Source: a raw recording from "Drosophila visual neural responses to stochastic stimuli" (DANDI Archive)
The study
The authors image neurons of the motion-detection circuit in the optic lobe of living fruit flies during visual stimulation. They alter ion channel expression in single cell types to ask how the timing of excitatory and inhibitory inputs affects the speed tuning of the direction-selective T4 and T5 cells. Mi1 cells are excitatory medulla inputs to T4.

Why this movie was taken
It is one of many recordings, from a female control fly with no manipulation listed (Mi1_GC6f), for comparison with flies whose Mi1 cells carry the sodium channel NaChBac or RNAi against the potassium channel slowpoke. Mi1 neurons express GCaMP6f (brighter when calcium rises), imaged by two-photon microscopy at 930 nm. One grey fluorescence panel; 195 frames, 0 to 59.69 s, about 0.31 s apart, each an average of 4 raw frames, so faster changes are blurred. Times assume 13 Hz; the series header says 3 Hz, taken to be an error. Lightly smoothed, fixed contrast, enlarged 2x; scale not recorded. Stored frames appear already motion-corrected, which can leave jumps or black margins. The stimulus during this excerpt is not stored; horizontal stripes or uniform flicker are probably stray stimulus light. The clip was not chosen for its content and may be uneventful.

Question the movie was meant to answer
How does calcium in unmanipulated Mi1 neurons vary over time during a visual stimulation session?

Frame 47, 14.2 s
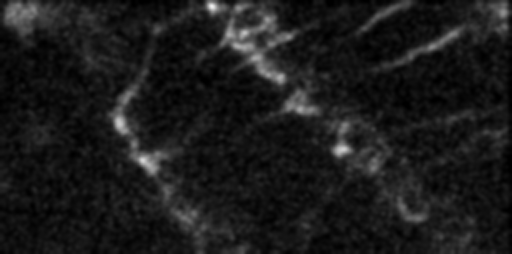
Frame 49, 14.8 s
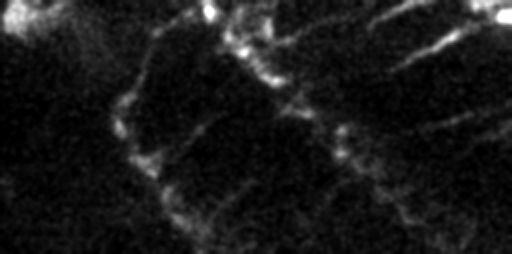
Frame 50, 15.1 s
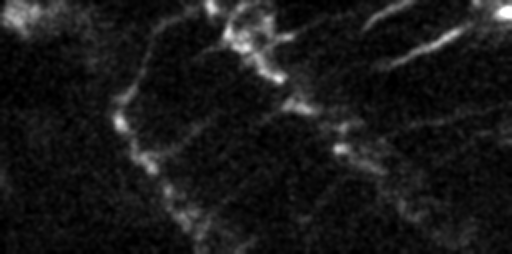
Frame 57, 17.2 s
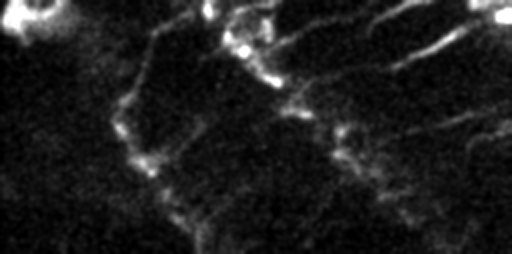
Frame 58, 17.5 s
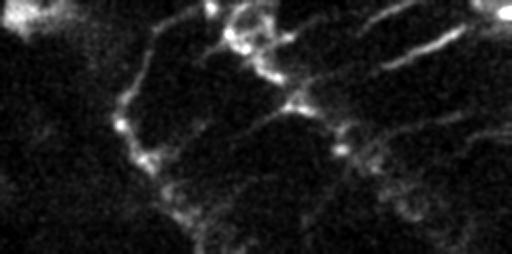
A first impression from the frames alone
Calcium builds over about four seconds but is lost in well under one second. Seen: in several high phases the brightest frames come late (about 17.5, 27.7, 37.5 and 48.0 s), four to five seconds after onset, and most of the signal is then lost within about 0.3 to 1 s. Known: GCaMP6f decays over some hundreds of milliseconds, so summation with that decay should level off early. The notes' explanation, summation under slow indicator decay, therefore looks insufficient. Inference: the stimulus may strengthen within each epoch, or Mi1 or its inputs may facilitate or lose inhibition slowly under sustained contrast. A growing response would be notable in a pathway expected to adapt to contrast.

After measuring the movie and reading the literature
Mi1 calcium climbs slowly, falls fast; cause unsettled
In one fly, calcium in Mi1 visual neurons climbed through all six periods of strong flicker and fell in about half a second; a fixed response read by a steep indicator gives a climb of the right average size, but a slow change in the neurons is not ruled out, and none of the three other control flies shows the climb.

Mi1 neurons carry light-increment signals to the motion-sensing T4 cells, a pathway expected to lower its gain under strong contrast. The first reader saw calcium climb for four to five seconds and then collapse, and asked whether the response grows when it should adapt.

The cause cannot be shown here: the stimulus, full-rate traces and behaviour are not available. The climb itself is real in this fly. It occurs in 6 of 6 high phases, with positive slopes after 1.5 s (mean/SE 7.3) and a late peak each time. The rise fits about 3 s (1.4-9.8), the fall 0.47 s (0.36-0.92). Early and late images match in pattern, position and sharpness. Frame averaging is too short to create it. It is weaker in the last phase, and one axon bundle does not share it.

Stray light in all six movies alternates about every 5 s between strong irregular flicker and quiet stripes, so the stimulus probably switches contrast (inference). Flicker strength stays level within a phase, although brightness was higher in the last third.

A fixed explanation works on average. Calcium relaxing over 1.2-1.5 s, read by a supralinear indicator, predicts the held-out climb with a mean residual of 0.000±0.019, even without light. Adding stray light lowers held-out error from 0.41 to 0.31, and an added ramp then worsens it. Four results go against this. Without light, the supralinear model still takes a ramp (0.103±0.027), as does the linear model with light (0.102±0.025). Light barely predicts which phases climb most (r 0.17): one climbs while light falls. Light from the future removes the ramp as well as past light does. One of five cycle swaps fails to restore the ramp clearly. I therefore withdraw the stronger claim that the climb follows screen light.

Across flies, late-early change is positive in only 6 of 15 phases in the three other controls and 3 of 6 in the NaChBac fly. In the slowpoke RNAi fly it is positive in 5 of 5, but few pixels are consistent and the signal peaks after strong flicker ends. A general property of control Mi1 cells is not supported.

The source paper could not be opened. The nearest paper opened, PMC10256145, shows contrast changing Mi1 time course over 1 s steps and describes switching-noise adaptation. What is left as new is a slow climb and fast fall in one fly. I put a fixed response with a steep indicator at about 50 % and genuine slow facilitation at 25 %.

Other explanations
1. Slow facilitation or disinhibition in Mi1 or its inputs. For: ramp term in every linear fit and in the supralinear fit without light; phase 5 climbs while light falls; 5 of 5 phases positive in the RNAi fly. Against: 0 of 3 other controls; no gain in held-out error once light is included; weak last phase. About 25 %.
2. Behavioural state locked to flicker in this fly. For: could explain differences between flies. Against: six-fold repetition needs tight locking; not testable. About 8 %.
3. Linear summation under indicator decay alone. For: simplest. Against: one constant cannot give a 3 s rise and 0.47 s fall; last-quarter residual +0.028. About 5 %.
4. Flicker contrast designed to grow. Against: flat stray-light SD. About 3 %.
5. Focus, motion or bleaching. Against: image match and reset on every phase. About 2 %.
The remaining 7 % is unassigned.

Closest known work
Nearest opened: PMC10256145 (Pirogova & Borst 2023). Same: Mi1, GCaMP6f, surround contrast changes amplitude and time course; model uses a 200 ms indicator filter. Differs: 1 s steps, no 5 s epochs. It describes Matulis et al. 2020 (PMC7003801, tried, not available): full-field binary noise switching between low and high contrast, adaptation in Mi1, and slower calcium signals at high contrast in dendrites. That may already include epoch-averaged calcium, which I could not check.
PMC5138832, opened: GCaMP6f Hill coefficient about 2-3; high-affinity GCaMP decay rates 1-5 per s at 20 C. PMC10522332, opened: says fly contrast adaptation is faster than 1-2 s. PMC11450186, PMC8371135, PMC13211874: passages opened, no such ramp there.
Left as new: only a 3 s climb and 0.5 s fall of mean Mi1 calcium, in 6 of 6 phases of one fly.

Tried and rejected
My first conclusion, that the climb mostly follows screen light: withdrawn after the phase-by-phase test (r 0.17).
My first statement that the climb is absent in all five other movies: narrowed after the failed RNAi map was recomputed with complete phases only.
Identical noise in every epoch: rejected, between-cycle correlation 0.07. Focus or position change: not supported. First optimiser stuck in several light-driven fits; refitted in checks. Light shifts and swaps: mixed, reported as such.

